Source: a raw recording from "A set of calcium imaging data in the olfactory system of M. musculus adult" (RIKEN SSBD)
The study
In vivo two-photon GCaMP imaging of the adult mouse olfactory system (sensory neuron cell bodies, their axon terminals in glomeruli, and mitral/tufted cells), comparing activity during different nasal airflows and during odors at several dilutions.

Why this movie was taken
One of a series on olfactory bulb mitral/tufted cells (dendrites in glomeruli, inferred), here with amyl acetate 1:10000 and continuous airflow replacing sniff pulses (inferred from labels); a companion uses periodic artificial sniffs, one per 0.6 s. The odor itself may be pulsed. Both panels show the same 509 x 24 µm strip, 0.66 µm per pixel, enlarged 3x. Top: GCaMP fluorescence (variant not recorded), gray, lightly smoothed. Bottom: dF/F against the 41-46 s mean, 4 µm blur: black no change, red +30%, yellow +80%, white +150% or more, blue -25%, cyan -50%. 188 frames, 0.106 s apart, each averaging 3 scans, cover 41.0-60.8 s of a 315 s recording. Stimulus times are not recorded; first odor onset near 48 s (of six presentations) is inferred from other sampled trials. No motion or bleaching correction; detector offset not subtracted. The recording may be uneventful.

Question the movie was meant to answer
Does mitral/tufted fluorescence change around odor presentation under continuous airflow and, if so, where and with what time course?

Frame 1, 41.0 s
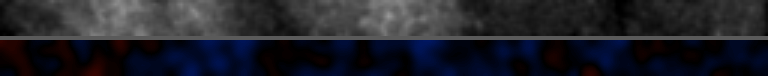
Mitral and tufted cells are the olfactory bulb's output neurons. Each typically sends one apical dendrite into a single glomerulus, where its tuft receives glutamate from sensory axons that all carry the same odorant receptor. Periglomerular and short-axon cells shape that input, and granule cells inhibit the lateral dendrites deeper down. Depolarization and spikes let calcium into the tuft, and GCaMP reports this with a lag, so slow changes are easier to follow than single spikes. Sniffing normally delivers odor in pulses and can itself drive sensory neurons mechanically. Steady airflow removes that rhythm, so the experiment asks whether dilute amyl acetate alone still changes output-cell activity, and in which glomeruli.

The neuropil is now at rest, probably several seconds before odor. Two broad brighter territories, one toward one end with an outer and an inner lobe, and one near the middle, are probably glomerular tufts rich in indicator, separated by dimmer tissue; their brightness mixes GCaMP expression, focus and resting calcium, so it does not rank activity. Calcium departs from its average by only a few percent anywhere. The largest coherent departure is a dip of about 4% across the inner lobe and the dimmer tissue beside it, small enough to be spontaneous fluctuation or noise.

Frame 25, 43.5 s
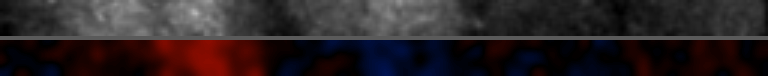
The inner lobe's output-cell tufts have just risen together, probably in a brief spontaneous burst several seconds before the inferred odor onset. Their GCaMP signal wanders within about 8% of baseline until 43.4 s, then reaches about +14% at 43.5 s across roughly 75 µm, close to the 78 µm median diameter of an adult mouse glomerulus [PMC12686850]. The dimmer tissue beside the lobe rises with it, as in this lobe's other fluctuations, so it probably belongs to the same glomerulus. The middle territory has been swinging on its own schedule, up about 6% at 41.5–41.8 s, down at 42.1 s, up about 8–10% at 42.5 and 43.0 s, and down about 8% at 43.3 s.

External tufted cells in bulb slices burst spontaneously at about 2–3 Hz, each with its tuft in one glomerulus [PMC5776129], and gap junctions and glutamate spillover can synchronize tufts there. In anesthetized rats, most spontaneous output-cell firing survives block of the olfactory nerve [PMC3166066], so an origin inside the bulb is plausible. Steady airflow driving sensory axons remains possible, because in the companion recording this lobe and the middle territory follow the artificial sniff pulses even before odor. Sideways tissue motion is too small, under about 0.7 µm, to explain the rise.

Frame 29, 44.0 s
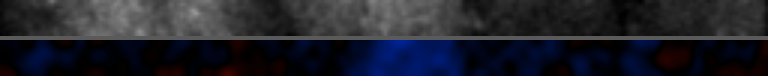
The inner tuft's calcium rise does not last, and the middle territory now falls below its own average. The inner lobe loses half its rise within about 0.1 s, nears baseline by 43.8 s, rises weakly again to about +7% at 43.9 s and is flat at 44.0 s. The middle territory takes a different course: about 3% up at 43.8 s, then about 9% below average across its whole width, some 75 µm, at 44.0 s.

Because the baseline includes spontaneous firing, such a dip could be a pause in tonic bursting, perhaps helped by periglomerular or short-axon inhibition between glomeruli. Fine processes in the middle territory look crisper at 43.6–43.8 s than at 44.0 s, but those in the other territories do not sharpen at the same moments. That argues against a focus change shared by the strip and fits brighter active processes within one glomerulus, or chance. Nothing yet suggests odor drive.

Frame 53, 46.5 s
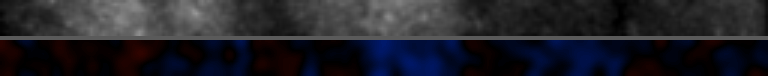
Single glomeruli rise and fall one at a time, which is the pattern expected if each one's output cells fluctuate together while largely independent of their neighbours. The inner lobe's territory falls about 7% at 44.4 s and rises about 10–12% over the same roughly 75 µm at 44.6 and 44.8 s; a patch of similar width in dim tissue beyond the middle territory rises about 6% at 44.7–44.8 s. The outer lobe rises about 4% at 45.2 s and the middle territory about 7% at 45.7 s, with the inner lobe weakly joining. The middle then makes its deepest fall so far, about 14% at 46.2 s, while the inner lobe is about 6% low; only the middle remains clearly low at 46.5 s.

Motion or defocus shared by the whole strip should not change territories at different times within repeated borders. Synchronized bursting among tufts sharing a glomerulus is a good candidate, with the dips perhaps pauses between bursts. The inner and middle lobes show almost no correlation so far and no regular rhythm, unlike the companion recording, where artificial sniffs drive them together once per 0.6 s. Changes stay small and reverse within about half a second, with no sustained, odor-like rise.

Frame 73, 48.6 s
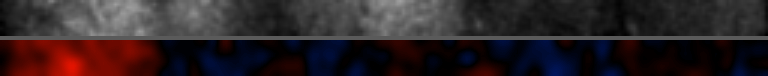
The middle glomerulus's output-cell tufts probably fired their strongest synchronized burst so far, and a different glomerulus has now risen almost as much. At 46.7–46.8 s GCaMP climbs to about +20% across the middle territory's roughly 75 µm, with sharp borders and only a faint rise in the tissue on one side. By 47.1 s the same area is below average, it stays as much as 11% low for much of the time until 47.8 s, and it rises only weakly, to about +8%, at 48.3–48.4 s. A burst followed by a pause, perhaps through periglomerular inhibition or the cells' own afterhyperpolarization, would explain this.

At 48.6 s the outer lobe and the dimmer tissue beyond it rise together to about +15% over about 100 µm, stopping near the inner lobe, which stays near baseline. That width could include a second glomerulus. The outer lobe has so far been the steadiest of the bright territories, within about 4% of its average, so this rise stands out for it.

It falls near the inferred odor onset, so sensory axons carrying amyl acetate input may be starting to drive these tufts. But the middle glomerulus made a larger rise before that time, so a rise that grows well beyond this or outlasts the usual half second would be better evidence.

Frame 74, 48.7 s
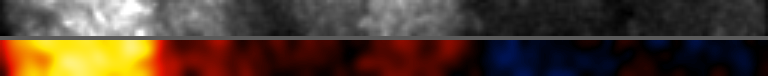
The mitral and tufted dendrites of the outer lobe have now fired together far more strongly than in any earlier fluctuation, which is the best candidate so far for an odor response. In about 0.1 s their GCaMP signal climbs from about +15% to roughly +60–105%, averaging about +80%, over the same 100 µm or so. The tuft texture brightens in place, including a compact process or small soma at the inner border, so motion is an unlikely cause.

The rise covers this width with no clear gap, which makes one large glomerulus more likely than I suggested, though two responding together remain possible. Amyl acetate reaching its sensory axons near the inferred onset probably supplies the glutamate: in the companion recording with artificial sniffs, the same territory makes an equally strong response at almost the same time in the trial, while clean-air sniffs leave it nearly unmoved. In slices, external tufted cells and dendritic coupling amplify such input into a nearly all-or-none glomerular burst, which could explain the steep rise.

The inner lobe rises to about +16%, at the top of its spontaneous range, and the middle territory to about +10%, within its own. Persistence is still untested.

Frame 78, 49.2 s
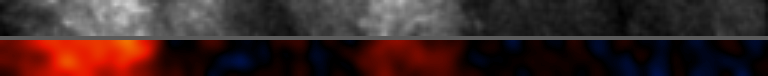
The outer lobe's mitral/tufted dendrites have fired a strong, brief burst that is already ending. GCaMP passes +150% across about half of the lobe or more at 48.8 s, averages about +120% at 48.9 s, drops to about +65% at 49.0 s and to +30% by 49.2 s. The territory falls together while its fine processes stay in place, so calcium entry probably stopped in all its tufts at once. Periglomerular inhibition or afterhyperpolarization could end such a burst even with odor present; falling sensory input could too.

The response is not confined to this lobe. The inner lobe reaches about +38% at 48.8 s, nearly three times its largest spontaneous rise, and is near baseline by 49.2 s. Its signal is flat across its own width instead of fading with distance from the outer lobe, which argues for its own response, perhaps from weaker sensory input. The strip of tissue between the inner lobe and the middle, about 40 µm wide and almost silent until now, rises to about +16% at 48.9 s, about 0.1 s after the other two peak, and is also back near baseline by 49.2 s. It is probably a separate glomerulus recruited weakly and slightly late. The middle territory holds about +8–19% throughout, still within its spontaneous amplitude.

Odor drive remains likely given size and timing, but one burst barely outlasting half a second is not yet a sustained response.

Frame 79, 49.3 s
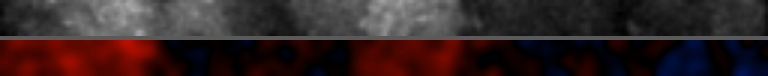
The outer lobe's output-cell dendrites are still clearing calcium after their burst, with no sign yet of renewed firing. Their GCaMP signal drops to about +14% at 49.3 s, roughly halving with each frame since 48.9 s. That steady decay fits calcium extrusion and unbinding from the indicator once calcium entry has stopped or nearly so. It also shows that this indicator can halve within about 0.1 s, so equally quick falls in the smaller fluctuations can be neural.

The middle glomerulus now nearly matches the outer lobe, holding about +10% across its usual width, while the inner lobe and the strip of tissue between them sit near baseline. Scattered light from the outer lobe therefore cannot explain it, because nearer tissue should then glow too. Weak odor input is possible, but the rise is no larger than earlier spontaneous ones. Changes of 1–2% in the dim tissue at the far end are no more than noise.

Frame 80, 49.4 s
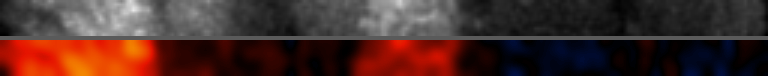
The outer lobe's output-cell dendrites have begun a second burst, about 0.7 s after the first one started, so whatever excites this glomerulus did not end with the first burst. Their GCaMP signal jumps within one frame from about +14% to roughly +25–55% across the same 100 µm or so, ending at the same inner border, where the compact process or soma brightens again in place.

Steady amyl acetate input repeatedly triggering external tufted bursts, separated by inhibition or afterhyperpolarization, could produce this; so could pulsed odor or a breathing-linked drive persisting despite the airflow. The last is less likely, because the inner and middle glomeruli, which follow every artificial sniff in the companion recording, showed no steady rhythm here before odor. Two bursts cannot establish a rhythm.

The middle glomerulus strengthens to around +19%. That amplitude only matches its spontaneous burst at 46.8 s, but the rise has now lasted about 0.7 s, longer than its earlier fluctuations, making weak odor drive more plausible. The inner lobe stays near baseline, about +6%, so recruitment remains selective.

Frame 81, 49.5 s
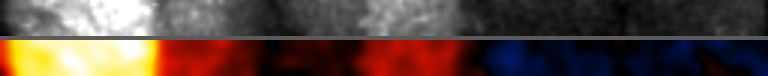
The outer lobe's output-cell dendrites are now fully committed to their second burst, which climbs almost as steeply as the first. Their GCaMP signal goes from about +40% to roughly +95–145%, averaging about +120%, in one frame, again stopping at the same inner border. This regrowth from a low level suggests that the excitatory drive persists and that each volley is amplified within the glomerulus, probably by external tufted cells and dendritic coupling. Sustained amyl acetate input remains the likeliest source, though pulsed odor or rhythmic, breathing-linked input could also set the timing.

The inner lobe rises with it again, to about +23%. Past its edge with the outer lobe, the rise is flat across its own width, then ends, which fits weak synaptic recruitment better than scattered light, though neither is excluded.

The middle glomerulus holds at about +20% instead of following this burst, so its activity is probably timed separately. The strip between the inner lobe and the middle, which joined the first burst, rises only about 4% now.

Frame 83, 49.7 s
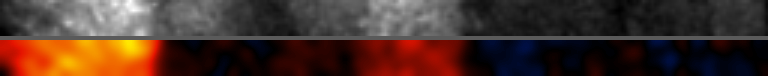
The outer lobe's output-cell dendrites have stopped their second burst together, after a course much like the first. GCaMP averages about +100% at 49.6 s, then falls across the whole territory to about +50% at 49.7 s. The peak is somewhat lower than before, about +120% on average against more than +140%, perhaps because inhibition lingers or sensory terminals release less glutamate. The repeat makes a burst-and-terminate cycle on continuing drive more plausible, but odor-evoked and breathing-linked timing remain unseparated.

The inner lobe falls faster: it loses about a third of its rise at 49.6 s, while the outer lobe loses about a fifth, and is near baseline at 49.7 s although the outer lobe is still at half its 49.6 s level. Scattered light should fall in proportion, so this favours the inner lobe's own weak, brief response. The companion recording agrees: there the inner lobe's second peak slightly exceeds the outer lobe's, which scatter could not produce.

The middle glomerulus holds about +17%, now for roughly a second, through the outer lobe's burst and decline. Its average over that second, about +14%, is far above anything it sustained for as long before, which strengthens the case for weak sustained drive.

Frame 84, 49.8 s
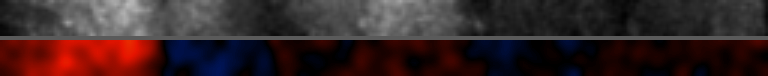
The outer lobe's output-cell dendrites are clearing the calcium from their second burst at much the same pace as after the first, falling from about +50% to +22% in one frame across the whole territory. Calcium entry has probably stopped throughout the glomerulus again.

The middle glomerulus drops within that frame from about +17% to +4%, so its main rise lasted about a second. That quick end, together with the outer lobe's second collapse, suggests that excitation is fading in both glomeruli at about the same time, as expected if one odor pulse drove them; a longer run of firing followed by a pause would also fit the middle.

The inner lobe is back within its resting range, about 4% below baseline after its weak response. The far tissue is flat or slightly up, which argues against a strip-wide focus or brightness change. Whether the outer lobe fires a third time will better test for continuing drive.

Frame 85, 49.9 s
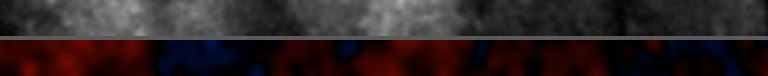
The outer lobe's output-cell dendrites have nearly finished clearing calcium from their second burst and have not begun a third. Their GCaMP signal falls by more than half again, from about +22% to +8%, below the +14% trough between the first two bursts, and about evenly across the lobe. A quiet gap also preceded the second burst, so this low signal does not yet show that excitatory drive has ended.

The middle glomerulus stays slightly raised at about +6%, so its activity has dropped but may not have stopped, though this is within ordinary flicker.

The inner lobe, about 3% below baseline, is within its spontaneous range, so there is no sign that the neighbouring burst left it inhibited.

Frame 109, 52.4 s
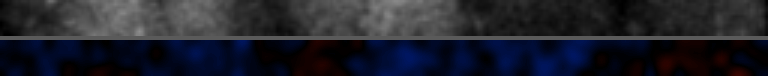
The outer lobe's glomerulus has gone quiet after two bursts, so its strong excitation seems to have lasted little more than a second. Its tufts return to baseline by 50.0 s and then stay within about 5% of it through 52.4 s, with no third burst, so my case for continuing drive is weaker. Amyl acetate input may have been brief, or receptor adaptation, presynaptic inhibition of sensory terminals or periglomerular inhibition may have dropped it below burst threshold. In the companion recording with artificial sniffs the same lobe sinks about 8% below baseline for two seconds after its response; here no such undershoot stands out from the ordinary flicker, so lasting suppression is not evident.

The inner and middle glomeruli are back to small, separate swings. The inner lobe rises about 12% at 50.2 s and dips about 6% at 51.2 s, while the middle dips about 9% across its own width at 50.6 s and rises about 5% at 51.6 s. From 51.7 s the middle then settles about 5–11% low, its longest low spell so far, while the inner lobe, outer lobe and tissue between stay near baseline. That is probably reduced tonic firing in that one glomerulus.

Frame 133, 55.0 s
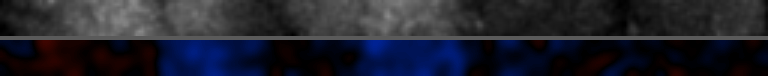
The glomeruli have returned to small, separately timed swings, and the outer lobe's output-cell dendrites fire no third burst. That lobe rises only about 5–7% at 52.6–52.9 s, so whatever drove its two bursts has probably ended or been suppressed below threshold.

The inner lobe is now the most active: its GCaMP signal reaches about +10% across its usual 75 µm or so at 53.3–53.4 s and about +9–13% at 54.1–54.2 s, near baseline between. The outer lobe is flat and the middle slightly low at those moments, which fits local synchronized bursting among its tufts better than odor drive.

By 55.0 s the inner and middle glomeruli are both about 9% below baseline within sharp borders, while the tissue between them and the outer lobe are not. A focus change across the strip would not spare these, so pauses in firing are likelier. Shared short-axon inhibition could align them, but coincidence is simpler, because the two have shown no correlation outside the odor response. The middle glomerulus has been mostly low since 51.7 s, with brief returns to about +3% near 53.2 and 54.3–54.6 s, possibly mild suppression.

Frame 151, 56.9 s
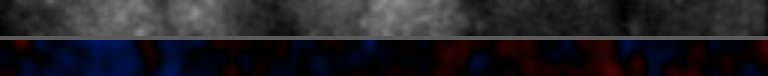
The glomeruli keep fluctuating independently, with no renewed odor-like burst. The inner lobe recovers from its dip by 55.3 s, while the middle glomerulus falls low again at 55.7–55.9 s and 56.2–56.5 s, about 10% below baseline within its usual sharp borders. The inner and middle low states therefore separate, which again makes their joint dip at 55.0 s look like coincidence.

The inner lobe's output-cell tufts probably fire two small synchronized bursts: GCaMP reaches about +10–12% across the territory at 56.0–56.1 s, returns to baseline by 56.4 s, reaches +12% again at 56.6 s and is back near baseline by 56.9 s. Both match its earlier spontaneous swings.

The middle glomerulus recovers to baseline by 56.8–56.9 s and the other territories have not declined, so bleaching cannot explain its low spell. Reduced tonic bursting, perhaps through periglomerular inhibition, fits better, but a link to the odor is unproven. At 55.9–56.0 s the dimmer tissue on the inner-lobe side rises about 6–7% while the middle is low or recovering, which supports a separate glomerulus there. The outer lobe stays near or slightly below baseline, supporting a short-lived response.

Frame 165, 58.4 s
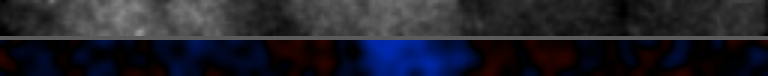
The middle glomerulus's output-cell tufts have slipped back into a low-calcium state, so their recovery at 56.9 s was only an interruption. Their GCaMP signal sits roughly 5–9% below baseline at 57.3–57.8 s, returns to baseline or just above at 58.0–58.2 s, then falls to about -12% by 58.4 s, always within the same borders some 75 µm apart. Because the baseline includes spontaneous bursting, this alternation fits pauses in tonic firing broken by a small synchronized burst. The cells' own afterhyperpolarization or periglomerular inhibition could produce the pauses; a link to the earlier odor remains unproven.

The dim tissue on the inner-lobe side stays at or just above baseline during these dips, in keeping with a separate glomerulus there and arguing against strip-wide defocus, though local pulsation remains possible. The inner lobe flickers between baseline and about 8% below it, and is still low at 58.2–58.3 s just as the middle recovers and falls again, showing separate timing. The outer lobe hovers near baseline without another burst.

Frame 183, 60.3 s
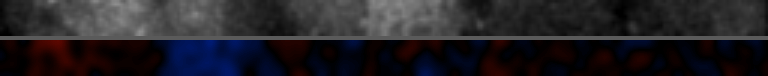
The glomeruli go on alternating between low and near-resting calcium on separate schedules, and none fires an odor-like burst. The middle glomerulus's output-cell tufts are mostly 5–11% below baseline until 59.5 s, with a brief partial recovery at 59.1 s, then return close to it at 59.6–59.9 s and, after a slight dip, again at 60.2–60.3 s. Low states of about half a second or longer outlive GCaMP's decay, so they probably reflect reduced tonic firing, through periglomerular inhibition or slow intrinsic currents. The repeated recoveries again argue against bleaching.

The inner lobe's tufts rise only to about +8% at 58.7 s while the middle stays about 10% low, perhaps a small synchronized burst, and are about 7% low by 60.3 s as the middle rests at baseline. Both are low together at 59.3–59.4 s. This mix of joint and opposite states further weakens shared inhibition as the cause of their dips.

The outer lobe rises only about 5%, slightly more in its outer part, at 60.0–60.1 s. Its two bursts near 49 s thus remain the only strong, probably odor-evoked response, largest by far in this territory and lasting little over a second.

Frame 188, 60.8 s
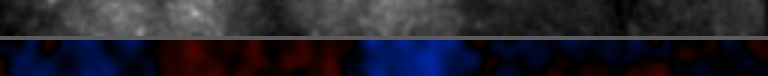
The inner and middle glomeruli trade states. The inner lobe's output-cell tufts come out of their pause and probably fire a small synchronized burst: GCaMP climbs from about 7% below baseline to near it by 60.5 s, reaches about +11% at 60.6–60.7 s, then falls to about +5% by 60.8 s.

The middle glomerulus starts falling at 60.5 s and reaches about -10% by 60.8 s within its usual borders. Several earlier inner rises also met a low middle, so lateral inhibition through short-axon cells is possible. However, the middle's fall begins before the inner signal passes baseline, and outside the odor response the two show essentially no correlation, in step or at short delays, so independent bursting and pausing fits better. In anesthetized mice, too, strong lateral inhibition reaches most output cells from only a few surrounding glomeruli [PMC6367436].

The tissue between them rises only about 3–4% as the middle falls, too little to interpret alone. The outer lobe flickers from about +3% to -4%, so its earlier weak rise was not a renewed odor response.

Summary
Mitral and tufted cells carry odor information out of the olfactory bulb. Their dendritic tufts receive glutamate from sensory axons within single glomeruli, and local interneurons shape that input. GCaMP reports the resulting calcium.

From 41.0 to 48.5 s, individual territories, probably glomeruli, rose and fell separately within fixed borders, usually for under half a second. This fits synchronized spontaneous bursting; the largest rise was about +20%, in the middle territory at 46.8 s.

Near the inferred odor onset, the outer lobe fired two strong bursts across about 100 µm. The first rose from 48.6 s and passed +150% in much of the lobe at 48.8 s; the second began at 49.4 s and averaged about +120% at 49.5 s. Each collapsed within a few tenths of a second, probably through inhibition, afterhyperpolarization or falling input. The inner lobe joined both (about +38% and +23%), the tissue between it and the middle joined the first (about +16%, slightly later), and the middle territory held about +14% on average for a second, until 49.7 s.

By 50.0 s the outer lobe was back at baseline. Small, mostly independent swings continued to 60.8 s, with the middle territory often low.

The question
The movie answers largely yes. Output-cell fluorescence clearly changes near the inferred odor onset under continuous airflow, mainly in the outer lobe, as two bursts about 0.7 s apart within little over a second (48.6–49.9 s; see 48.7 and 49.5 s). Weaker changes reach three neighbours: the inner lobe with each burst, the between tissue with the first, and the middle as a one-second rise that matches its spontaneous peaks in size but far exceeds them in duration. The 41.0 and 55.0 s frames show much smaller changes before and after.

Odor is the likeliest cause. In the companion recording of the same strip with artificial sniffs, the outer lobe responds at nearly the same time and size (peak about 0.2 s later), although clean-air sniffs barely move it. There the inner and middle glomeruli pulse together with each sniff before odor; under steady flow that shared rhythm is absent. Stimulus times remain unrecorded, one presentation per condition is seen, and no blank trial is shown.

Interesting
1. The outer lobe fired two similar bursts separated by a near-complete calcium decay, despite nominally steady airflow. An intrinsic burst-and-terminate circuit, residual breathing or pulsed odor could set the 0.7 s interval; breathing is less likely, because no steady rhythm appears in the flow-sensitive inner and middle glomeruli before odor. The two bursts are certain, but a rhythm is not. Recording respiration and odor concentration, imaging sensory terminals, and blocking GABA receptors would separate these.

2. The inner lobe's second rise fell to baseline by 49.7 s while the outer lobe was still near +50%, and with artificial sniffs its second peak slightly exceeds the outer lobe's, so scattered light alone cannot explain it. Weak sensory input or lateral excitation could recruit it; I am fairly confident that it responds itself. Repeated presentations, sparser labelling and a concentration series would test this.

3. The middle glomerulus was often 5–12% low after 51.7 s, with repeated recoveries, while the other territories were not. This could be reduced tonic bursting, perhaps post-odor inhibition. The low states are fairly secure, but the odor link is weak because similar dips occurred before odor, at 46.2 and 47.2–47.8 s, and the companion shows no such shift. Blank trials, a structural marker for focus, and silencing short-axon or periglomerular cells would test it.

